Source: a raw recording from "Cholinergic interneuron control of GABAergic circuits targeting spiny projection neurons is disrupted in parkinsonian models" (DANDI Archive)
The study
The authors compare striatal circuits in brain slices from control mice and mouse models of Parkinson's disease, asking how cholinergic interneurons act on GABAergic interneurons that regulate spiny projection neurons.

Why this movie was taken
It is one of many repeated trials, collected to compare electrically evoked acetylcholine release between control and model mice; it was not picked for what it shows. A 280 µm sagittal slice of live striatum (male C57BL/6 mouse; keywords list dopamine depletion) is imaged by two-photon at 920 nm. GRAB-ACh3.0 is a membrane sensor that brightens when it binds extracellular acetylcholine. Left: fluorescence, fixed contrast. Right: dF/F against the 3 s before the pulse, from -20% (black) to +150% (white). The disc is 50 µm across; black corners and central dot are unscanned. Clip 0 to 9.402 s, 184 frames, about 51 ms apart. A single electrical pulse is logged at 4.95 s, from a bipolar electrode outside the field. Frames are smoothed over three frames and in space, so onset is slightly blurred in time and fine detail is lost; fine flicker is photon noise. Motion and bleaching are uncorrected. No cells are labelled.

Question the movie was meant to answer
Does the acetylcholine signal change around the single pulse in this field, and if so when, where, by how much and for how long?

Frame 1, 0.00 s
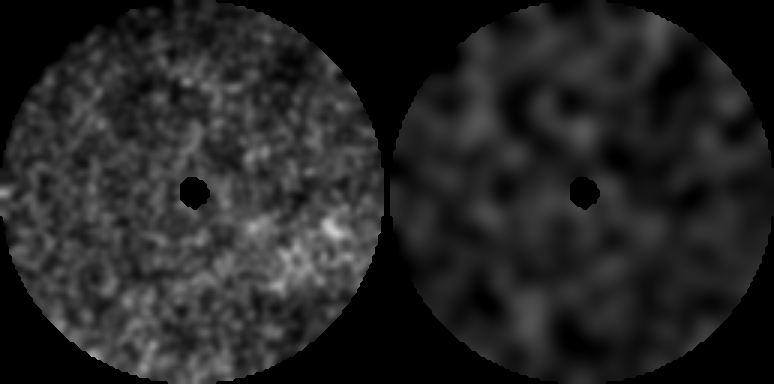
Acetylcholine in this patch of striatum comes mainly from cholinergic interneurons, about 1 to 2% of striatal neurons, whose dense axons branch among the spiny projection neurons and GABAergic interneurons. In other slice work these cells fire spontaneously at a few hertz. Acetylcholine released from their varicosities reaches muscarinic and nicotinic receptors before acetylcholinesterase breaks it down, usually within tens to hundreds of milliseconds, and M2/M4 autoreceptors limit further release. Dopamine acting on D2 receptors also restrains these cells, so dopamine loss in the model may alter release. The pulse at 4.95 s should excite local axons directly and synchronously, testing how much acetylcholine they release and how quickly it is cleared.

For now the tissue is unstimulated. GRAB-ACh3.0 gives a dim, granular signal throughout the neuropil, and dF/F stays close to baseline, with scattered mottling that looks like photon noise rather than local release. One patch of neuropil, to one side of the field's centre, is brighter in raw fluorescence but does not stand out in dF/F, so it probably holds more sensor-bearing membrane rather than an ongoing release event. Dimmer areas may be somata or fibre bundles, but no cells are labelled. Resting fluorescence alone cannot give the tonic acetylcholine level.

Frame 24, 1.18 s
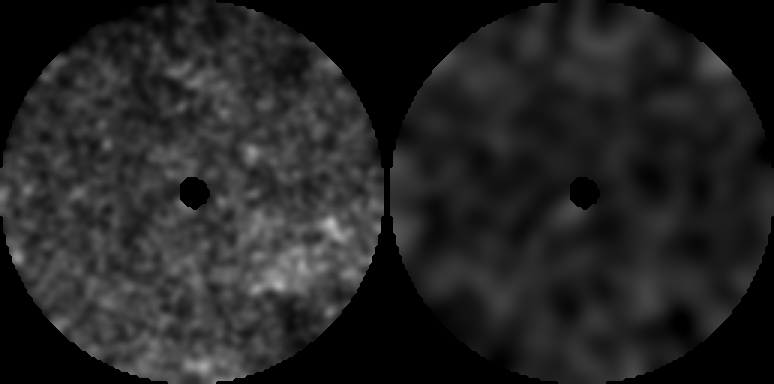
Acetylcholine shows no resolvable change across this unstimulated second: the faint dF/F patches shift position from moment to moment and none persists or spreads, as expected of photon noise. Cholinergic interneurons may still be firing at their own pace, but their spikes are usually unsynchronised in slices, and acetylcholinesterase would probably clear each small release before it summed into a signal this sensor and smoothing could show. The quiet trace therefore rules out a large, field-wide spontaneous release here, not ongoing tonic release.

The brighter neuropil patch keeps its place and shape in raw fluorescence while its dF/F stays near baseline, which supports the earlier reading that it holds more sensor-bearing membrane. Its steady position also suggests the slice is not drifting noticeably, so this stretch offers a stable reference for the evoked response.

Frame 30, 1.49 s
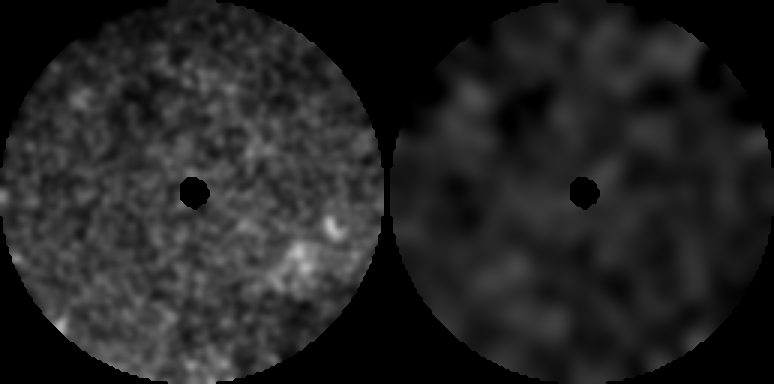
Acetylcholine remains at its unstimulated level, with no release event that stands out from noise. Toward one edge of the field, a faint rise in dF/F lasts about two or three frames beside an equally brief dip. Because each frame is averaged with its neighbours, chance photon noise can persist that long. A rise paired with a dip, and no spread into surrounding neuropil, gives little reason to infer release from a varicosity, although one small spontaneous release could be hidden at this level.

The sensor-rich neuropil looks slightly more compact, and a small neighbouring spot sharpens, without a matching dF/F increase. This is probably noise or a slight focus shift rather than acetylcholine binding, so my earlier statement that the patch kept its shape was a little too strong. Its location still holds, so the baseline remains usable.

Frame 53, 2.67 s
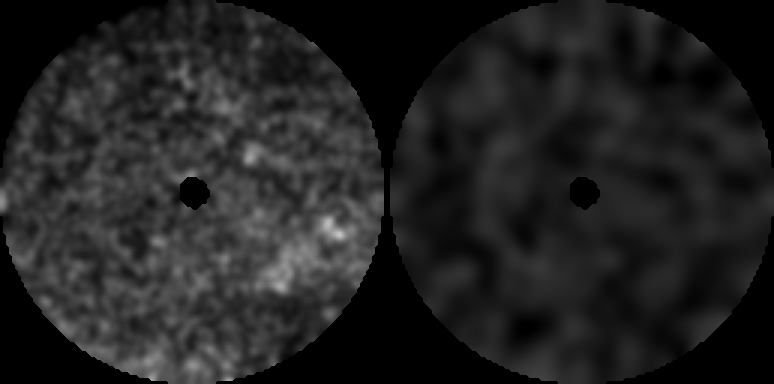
Acetylcholine stays at its unstimulated level, with no release event distinguishable from noise. The faint dF/F rises and dips rearrange from moment to moment, and none grows or spreads as transmitter from a cluster of synchronously active varicosities would. From 1.95 s these frames belong to the 3 s reference period, so their average dF/F must lie near zero. The more independent evidence is the earlier frames, which averaged only about 1-3% higher. The field is therefore dimming by roughly 1% per second, a drift too small to be marked bleaching or a large fall in tonic acetylcholine, and slight bleaching is the likelier cause.

The small spot beside the sensor-rich neuropil keeps returning in the same place without a lasting dF/F rise, so it is probably a fixed sensor-bearing structure, perhaps a process or membrane fold; my earlier noise or focus explanation fits only its changes in sharpness. Spontaneous firing by cholinergic interneurons may continue below detection, since the sensor reports acetylcholine rather than spikes.

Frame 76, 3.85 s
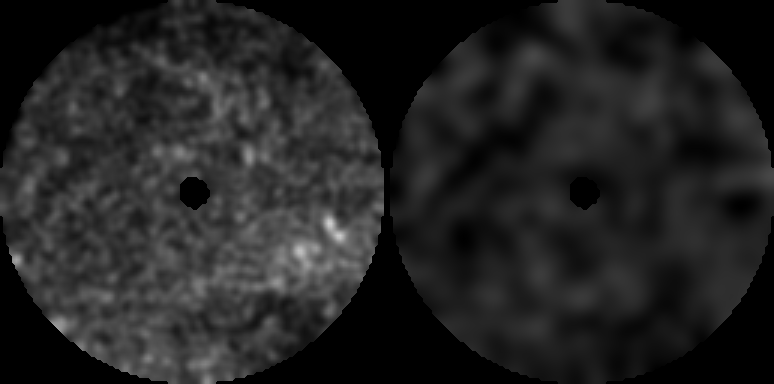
Acetylcholine stays at its unstimulated level, about a second before the pulse, and no release event rises above the noise. A faint oval dF/F rise near one edge at 3.44 s is gone by 3.65 s, and a narrow dip crosses the same region at 3.85 s. Neither grows or spreads, and both match the flicker elsewhere, so neither can be assigned to release at varicosities. If cholinergic interneurons are firing here, their output is too sparse, too unsynchronised or too quickly hydrolysed to show.

The sensor-rich neuropil and its neighbouring spot stay in place, as does a smaller spot nearer the centre, which is probably another fixed sensor-bearing membrane. The dim zone bordering the rich neuropil also persists, so it probably contains little sensor, perhaps because a soma or fibre bundle lies there. This stability argues against appreciable drift, so a sudden, widespread rise after the pulse would be hard to attribute to slice movement.

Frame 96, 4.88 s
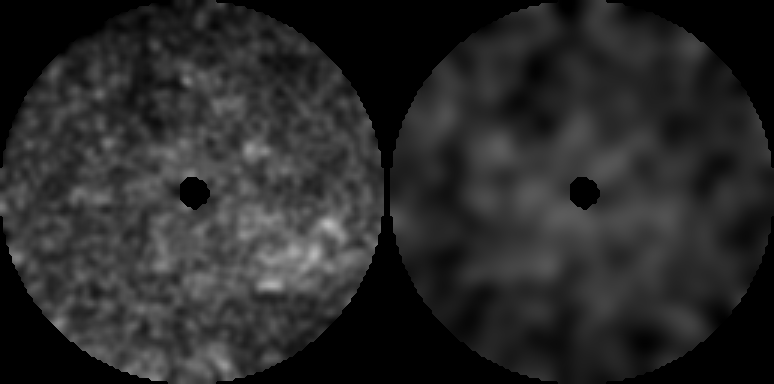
Acetylcholine stays at its unstimulated level through 4.73 s, then the sensor shows what is probably the diluted leading edge of the evoked response. At 4.88 s a broad dF/F rise, roughly 15 to 25%, covers much of the central field, while the rim stays near baseline. It is wider and more coherent than the earlier patches, as expected if many cholinergic varicosities release together.

The label precedes the 4.95 s pulse, but three-frame averaging mixes in the next frame, which probably spans the pulse, so this is not evidence of spontaneous release before it. The central bias need not mark a release hotspot: if the scan spirals inward, the centre would be sampled later, after the pulse. A spontaneous burst or unusually large noise remains possible until later frames show whether the rise grows and fills the field. The sensor-rich neuropil keeps its place, arguing against a large slice movement.

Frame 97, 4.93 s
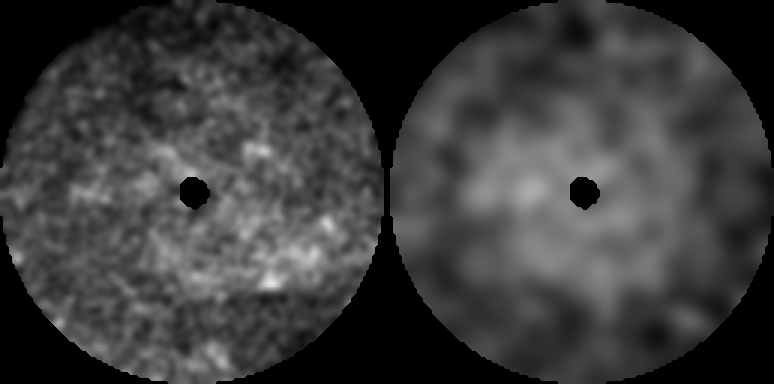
Acetylcholine is now rising across the field, so the broad signal at 4.88 s was very probably the start of the evoked response rather than a chance burst. The pulse probably fires cholinergic axons together, and calcium entry then releases acetylcholine from many varicosities. GRAB-ACh3.0 dF/F more than doubles in the central neuropil, to roughly 50-70%, and begins to lift at the rim, to about 10-30%.

This pattern supports the inward-scan explanation. If the pulse arrived partway through a frame, the centre would now average two post-pulse samples and the rim only one, so the gradient does not show acetylcholine spreading outward. A small spot beside the centre reaches about 90%, perhaps near a cluster of active varicosities, though noise over dim neuropil could do this. The sensor-rich neuropil stays in place without leading the dF/F rise, which argues against slice movement. The averaging blurs the true onset and rise speed.

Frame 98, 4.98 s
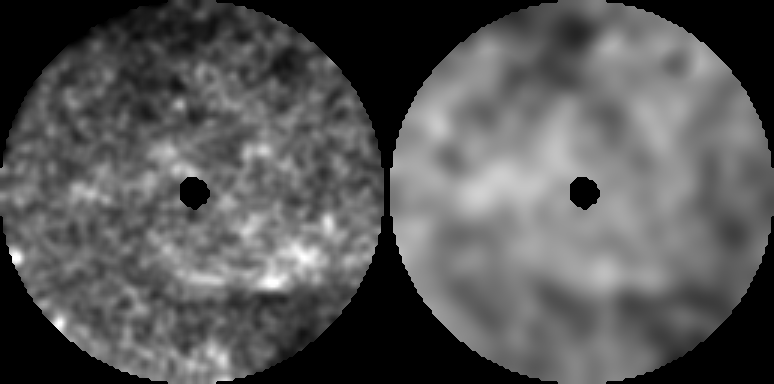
Acetylcholine now reaches sensors across nearly the whole field, as expected if the pulse recruited cholinergic axons throughout this neuropil together. GRAB-ACh3.0 dF/F is roughly 70-90% in the central neuropil but still about 45-75% toward the rim, averaging about 65% overall. The narrowing lag fits the inward-scan account of the earlier gradient, although brief diffusion cannot be excluded at this frame rate. The sensor-rich neuropil also brightens in raw fluorescence without moving, so slice displacement is an unlikely cause.

Local differences remain. A band beside the centre reaches about 100-120%, but its peak has shifted to a neighbouring patch, weakening my suggestion of a small, fixed release site at the earlier spot. Two zones, near one edge and bordering the rich neuropil, lag at about 15-50%. The first is dim in raw fluorescence; the second has a dim core, but much of it rests at about the field's average brightness, so scarce sensor alone does not explain its weak response. Somata or fibre bundles with few varicosities, or background light that does not respond to acetylcholine, could. The averaging still hides whether release has ended and only sensor binding continues.

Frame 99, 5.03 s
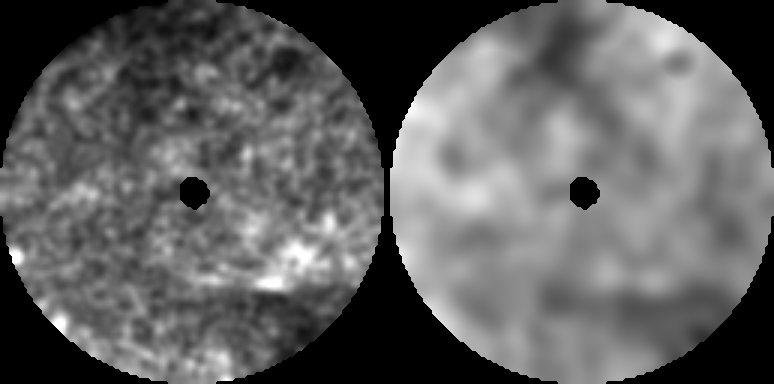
Acetylcholine signalling is at its evoked peak for the field as a whole, averaging about 75% dF/F. In the central neuropil GRAB-ACh3.0 levels off or slips to about 70-85%, while sensors toward the rim keep brightening and only now match it, as late sampling of the rim would produce. Release from synchronously excited axons is probably brief, so this plateau may reflect bound sensor outlasting release as clearance begins, but averaging hides that balance.

Scan order does not explain why one flank now reaches about 110-140%. Its resting fluorescence is about a fifth below the field's, which enlarges a fractional change, but its absolute rise is also nearly a third larger, so more acetylcholine, perhaps from denser varicosities, or more responsive membrane probably contributes. The strong patch between it and the centre persists near 120% at ordinary resting brightness. Its absolute rise is about twice the field's, so dim baseline cannot account for it.

The two weakly responding zones still lag at about 25-45%. A small spot near the opposite rim is also dim in both views; at about 4 µm, it is more likely a fibre bundle, dendrite or capillary than a whole soma.

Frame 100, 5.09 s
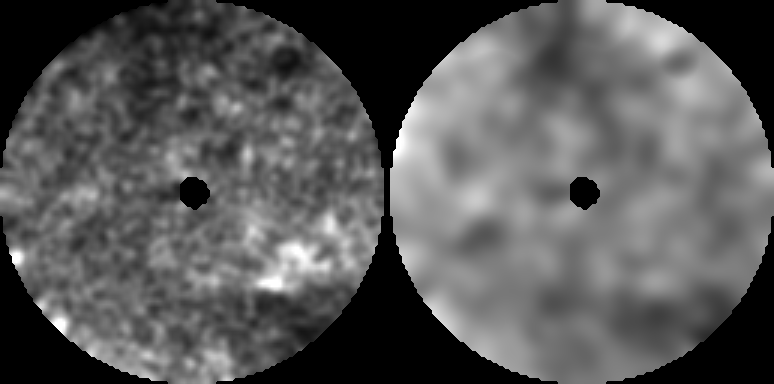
Acetylcholine signalling has probably just passed its peak, about 0.1 s after the pulse. GRAB-ACh3.0 dF/F slips from roughly 70-80% to 60-70% across much of the field, and most of the rim has stopped rising and is dimming too. A decline this broad suggests that acetylcholinesterase and diffusion now outpace any remaining release, though the step is small and needs later frames to confirm it. The sensor releases acetylcholine slowly, so free transmitter may already have fallen further than the fluorescence shows.

The bright flank also fades, except for a thin strip at its outermost margin that now touches the display ceiling of 150%, so its true size cannot be read. The strong patch inside it eases to about 105-115%. Its lead over the field has lasted across frames that share no raw data, which favours a real local difference in release or responsive membrane over noise. The two weakly responding zones stay at about 20-40%, and the small spot near the opposite rim remains dim, as expected of fixed structures with little responsive membrane. Fixed raw landmarks argue against movement causing the decline.

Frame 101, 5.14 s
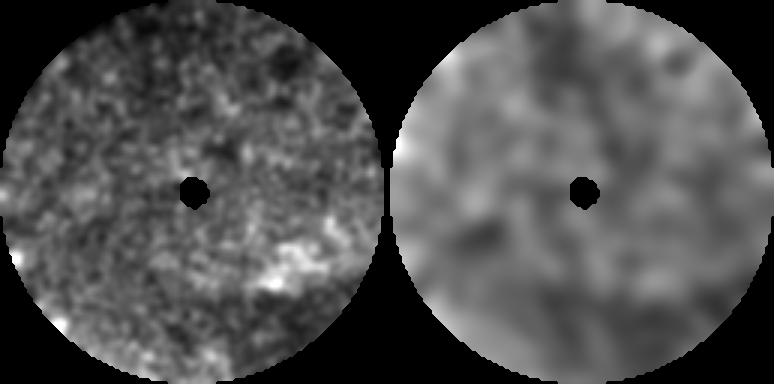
Acetylcholine signalling is now in its falling phase, which supports the earlier reading that the peak came about 0.1 s or less after the pulse. GRAB-ACh3.0 dF/F eases again, to roughly 45-65% across most of the neuropil, averaging 54%. This frame shares no raw data with the one at 4.98 s, when the central neuropil read 70-90% against about 55% now, so the drop is not just averaged noise. It occurs on both sides of the field at once, as expected if acetylcholinesterase and diffusion clear transmitter throughout the neuropil. Slow unbinding from the sensor probably makes free acetylcholine's fall look more gradual.

The strong patch fades to about 80-90% but stays in place, while dim-responding neuropil beside it dips to about 20-30%. That contrast could reflect uneven varicosities, background light or noise. The strip at the outer flank narrows but still reaches the display ceiling, so its true size and decay cannot be read here.

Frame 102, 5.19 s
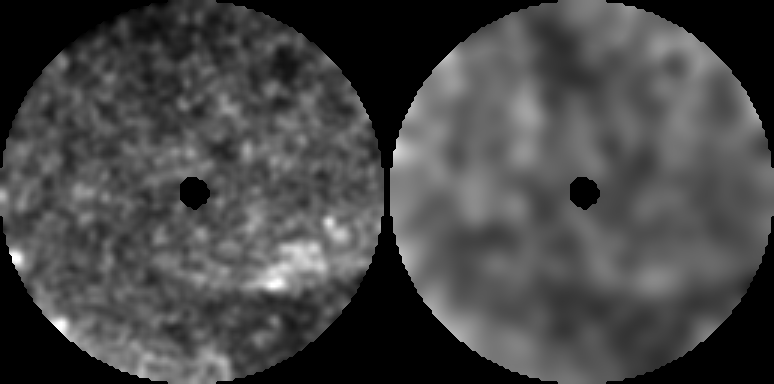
Acetylcholine signalling keeps falling about 0.24 s after the pulse, with no second field-wide rise to suggest another synchronous release. GRAB-ACh3.0 dF/F is now roughly 35-55% across much of the neuropil, averaging 44% against 54% one frame earlier, so about two fifths of the peak has gone while a clear response remains. Acetylcholinesterase and diffusion have probably already removed much of the free transmitter, and the remaining signal partly reflects slow unbinding. M2/M4 autoreceptors could be limiting further release, but this trace cannot show that.

The outer-flank strip drops below the display ceiling to about 120%, so clearance reaches even the strongest-responding margin, though its earlier peak remains unknown. The strong patch fades to about 70-75%. A band nearer the centre lengthens and reaches about 85%, but it grows from an already brighter spot without spreading, so overlapping frames and noise explain it better than renewed local release. The sensor-rich neuropil stays in place, arguing against movement.

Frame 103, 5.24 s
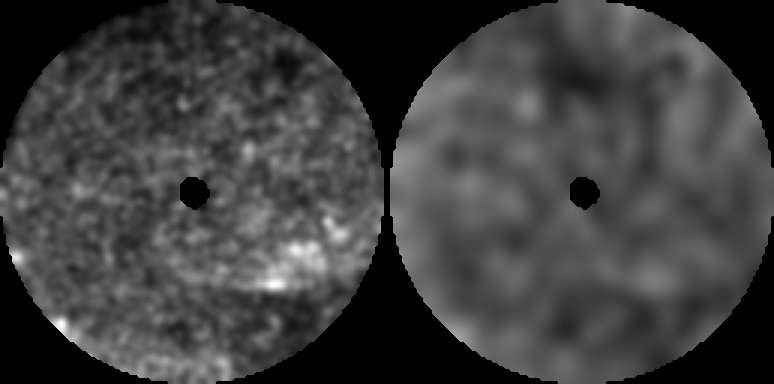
Acetylcholine signalling has fallen to just under half its peak, roughly 0.3 s after the pulse. GRAB-ACh3.0 dF/F is now about 25-40% across much of the neuropil, against 55-80% at 5.09 s, the latest earlier frame that shares no raw data with this one. The sensor's own unbinding may set part of this pace, but clearance probably matters too: inhibiting acetylcholinesterase prolongs electrically evoked GRAB-ACh signals in striatal slices (PMC13449880). The fall here is also faster than the 0.9-3.7 s off-times quoted for this sensor after electrical stimulation (PMC9363114), so those values cannot be a fixed limit set by unbinding.

The outer-flank strip drops most, from about 120% to 70-80%, so the strongest-responding margin is losing its lead and the field is becoming more even. The band nearer the centre shrinks to a spot near 70%, supporting noise rather than renewed release as the reason it lengthened. One small part of the raw-dim zone near one edge is already close to baseline, but the zone as a whole still responds weakly and noise could explain the difference. Most of the neuropil has not yet recovered.

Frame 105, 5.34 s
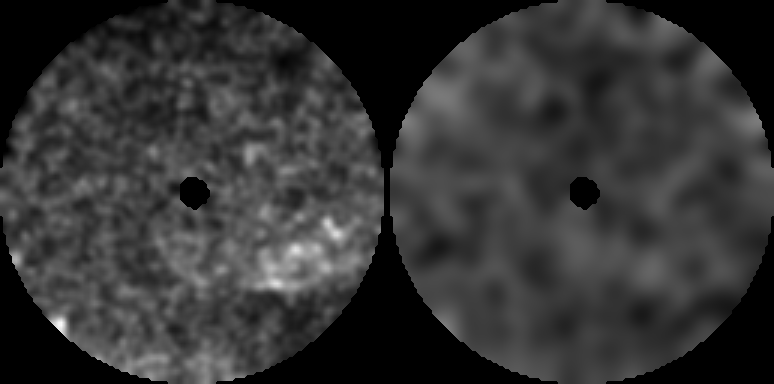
Acetylcholine signalling keeps falling about 0.4 s after the pulse, with no sign of renewed field-wide release. GRAB-ACh3.0 dF/F is now roughly 15-30% across much of the neuropil, against 35-55% at 5.19 s, a frame that shares no raw data with this one, so only about a third or less of the peak remains. The loss per frame has shrunk from about 11 percentage points to about 6, while the share lost has stayed near one fifth of what remained. A fall in proportion to the signal is what first-order clearance and sensor unbinding would give after a brief release, but it cannot separate the two.

The strongly responding flank has largely lost its lead: one patch near its margin still reads about 45-50%, while neuropil farther along it approaches baseline. The spot that was near 70% also fades, giving no support for continuing local release. Such small contrasts are increasingly comparable to photon noise. The sensor-rich neuropil dims in raw fluorescence without shifting, as expected if sensors are losing bound acetylcholine.

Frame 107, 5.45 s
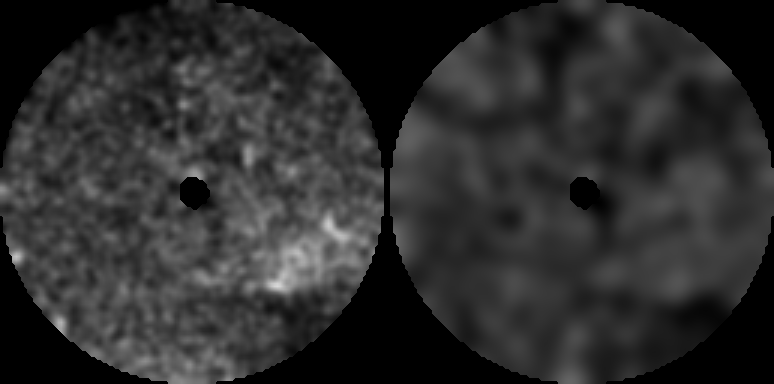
Acetylcholine signalling is nearing its pre-pulse level about 0.5 s after the pulse, but a small response remains across the field. GRAB-ACh3.0 dF/F is now roughly 5-20% across much of the neuropil, averaging about 12%, down from 15-30%, with scattered areas near 25-30%. Each frame still loses about a fifth to a quarter of what remained, so the fall continues as one exponential with a time constant of about 0.2 s and no separate slow tail. Its smaller absolute steps therefore do not require lingering acetylcholine.

The patch at the strongly responding flank falls from about 45-50% to 25-30%, giving no sign of sustained release there. The zone bordering the sensor-rich neuropil and a few spots near the centre read at or slightly below baseline. In other work cholinergic interneurons can pause after activation, which might lower tonic acetylcholine, but these small, patchy dips do not show a pause.

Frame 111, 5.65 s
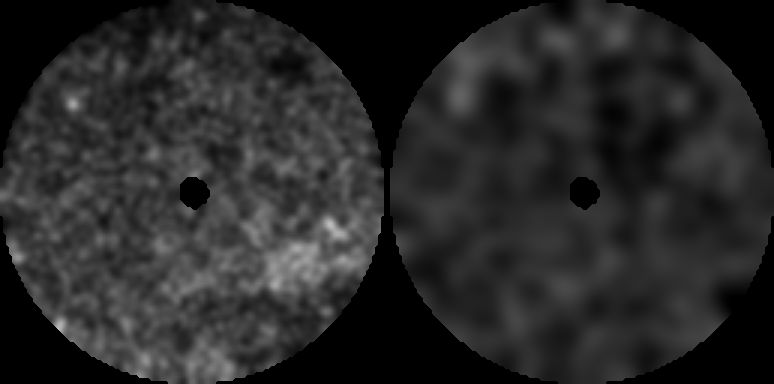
Acetylcholine signalling has returned close to its pre-pulse level about 0.7 s after the pulse. GRAB-ACh3.0 dF/F falls from roughly 5-20% to about 0-10% across most of the neuropil, and these two frames share no raw data. The field average of about 7% is still several times its own baseline fluctuation of about 1%, so a small residue remains. The loss of about 5 percentage points over 0.2 s is slow in absolute terms, but it is close to what the earlier exponential fall would leave. A faint slower tail is therefore only a possibility; the last bound sensors are probably still releasing acetylcholine while free transmitter stays low.

Neuropil beside the centre reads about 5-15% below baseline for several frames, longer than averaging alone explains, though the dip changes shape. Lower tonic acetylcholine during a pause in interneuron firing could contribute, but the rest of the field shows no matching undershoot, so local noise is as likely. Near one edge, a spot brightens in raw fluorescence with a dF/F rise to about 30%; it is too brief and confined to call renewed release.

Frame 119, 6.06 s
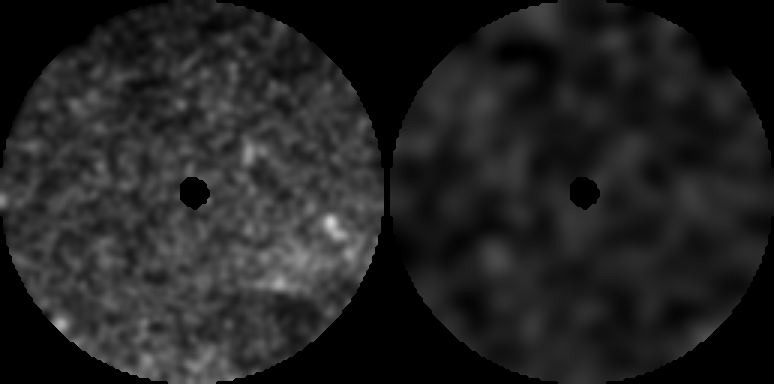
Acetylcholine signalling is back at its pre-pulse level as far as this sensor can show, about 1.1 s after the pulse. GRAB-ACh3.0 dF/F eases from about 0-10% to within several percent of zero across most of the neuropil, with only shifting mottling like that before the pulse. Any small residue at 5.65 s has therefore probably gone, as expected once acetylcholinesterase has cleared the evoked acetylcholine and the sensors have unbound. No second field-wide rise appears, so this single pulse gave one transient lasting roughly 0.6-0.8 s above noise.

The dip beside the centre breaks up by 5.81 s, and later dips appear elsewhere, which weakens the interneuron-pause idea and favours noise. The spot near the edge also fades, and a brief rise at the nearby rim is gone by about 5.91 s, so neither suggests renewed release. Slight bleaching could hide a faint remainder. The sensor-rich neuropil looks a little dimmer but keeps its place.

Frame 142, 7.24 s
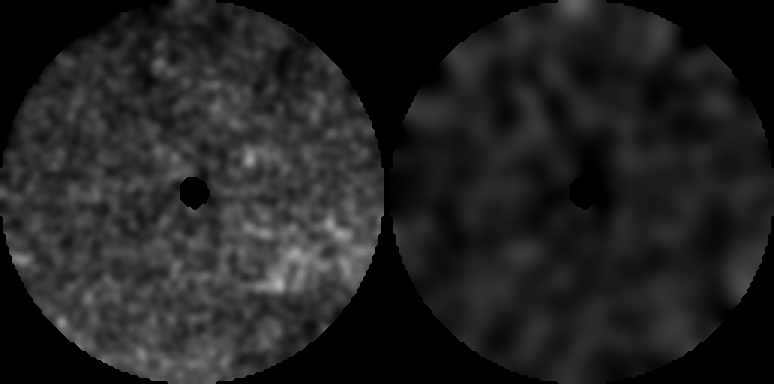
Acetylcholine stays at its pre-pulse level from about 1.1 to 2.3 s after the pulse, so the evoked transient has ended without a delayed second release that this sensor can resolve. GRAB-ACh3.0 dF/F remains within several percent of zero across most of the neuropil, with only shifting mottling. The field average sits about 1% below zero, no lower than the slow dimming before the pulse would predict, so it is not an undershoot. In other work, activated cholinergic interneurons can pause and then fire in a rebound. Here neither a sustained field-wide dip nor a later rise appears, but a loosely synchronised pause or rebound could be too small to see.

The dip beside the unscanned centre at 7.24 s is absent at 7.04 s, so it is probably noise. Small lifts recur near one raw-dim rim, where weak resting fluorescence makes dF/F noisier, and they do not spread inward. The spot beside the sensor-rich neuropil fades at 6.68 s, returns by 6.83 s and fades again at 7.24 s without moving, which suggests noise or slight focus changes rather than acetylcholine binding.

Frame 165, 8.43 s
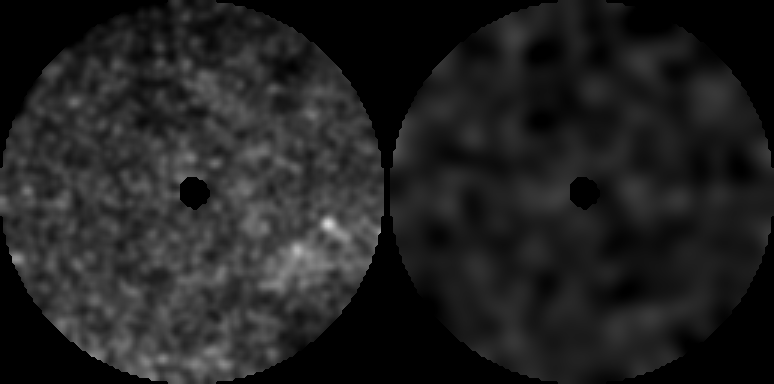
Acetylcholine stays at its pre-pulse level from about 2.3 to 3.5 s after the pulse, with no delayed release or lasting undershoot that the sensor can resolve. GRAB-ACh3.0 dF/F remains within several percent of zero across most of the neuropil, and its mottling rearranges without any patch growing or spreading. The dip beside the unscanned centre and the lift at the raw-dim rim are both gone by 7.45 s, which supports reading them as noise.

The return to baseline argues against marked bleaching or a large, lasting shift in tonic acetylcholine, though small opposing changes could cancel. It does not show that the cholinergic axons have recovered their ability to release: vesicle depletion or autoreceptor inhibition could persist unseen, and only a second pulse would test that. The spot beside the sensor-rich neuropil is clear again by 7.66 s and varies in sharpness afterwards without a matching dF/F rise, consistent with a fixed membrane structure rather than local release.

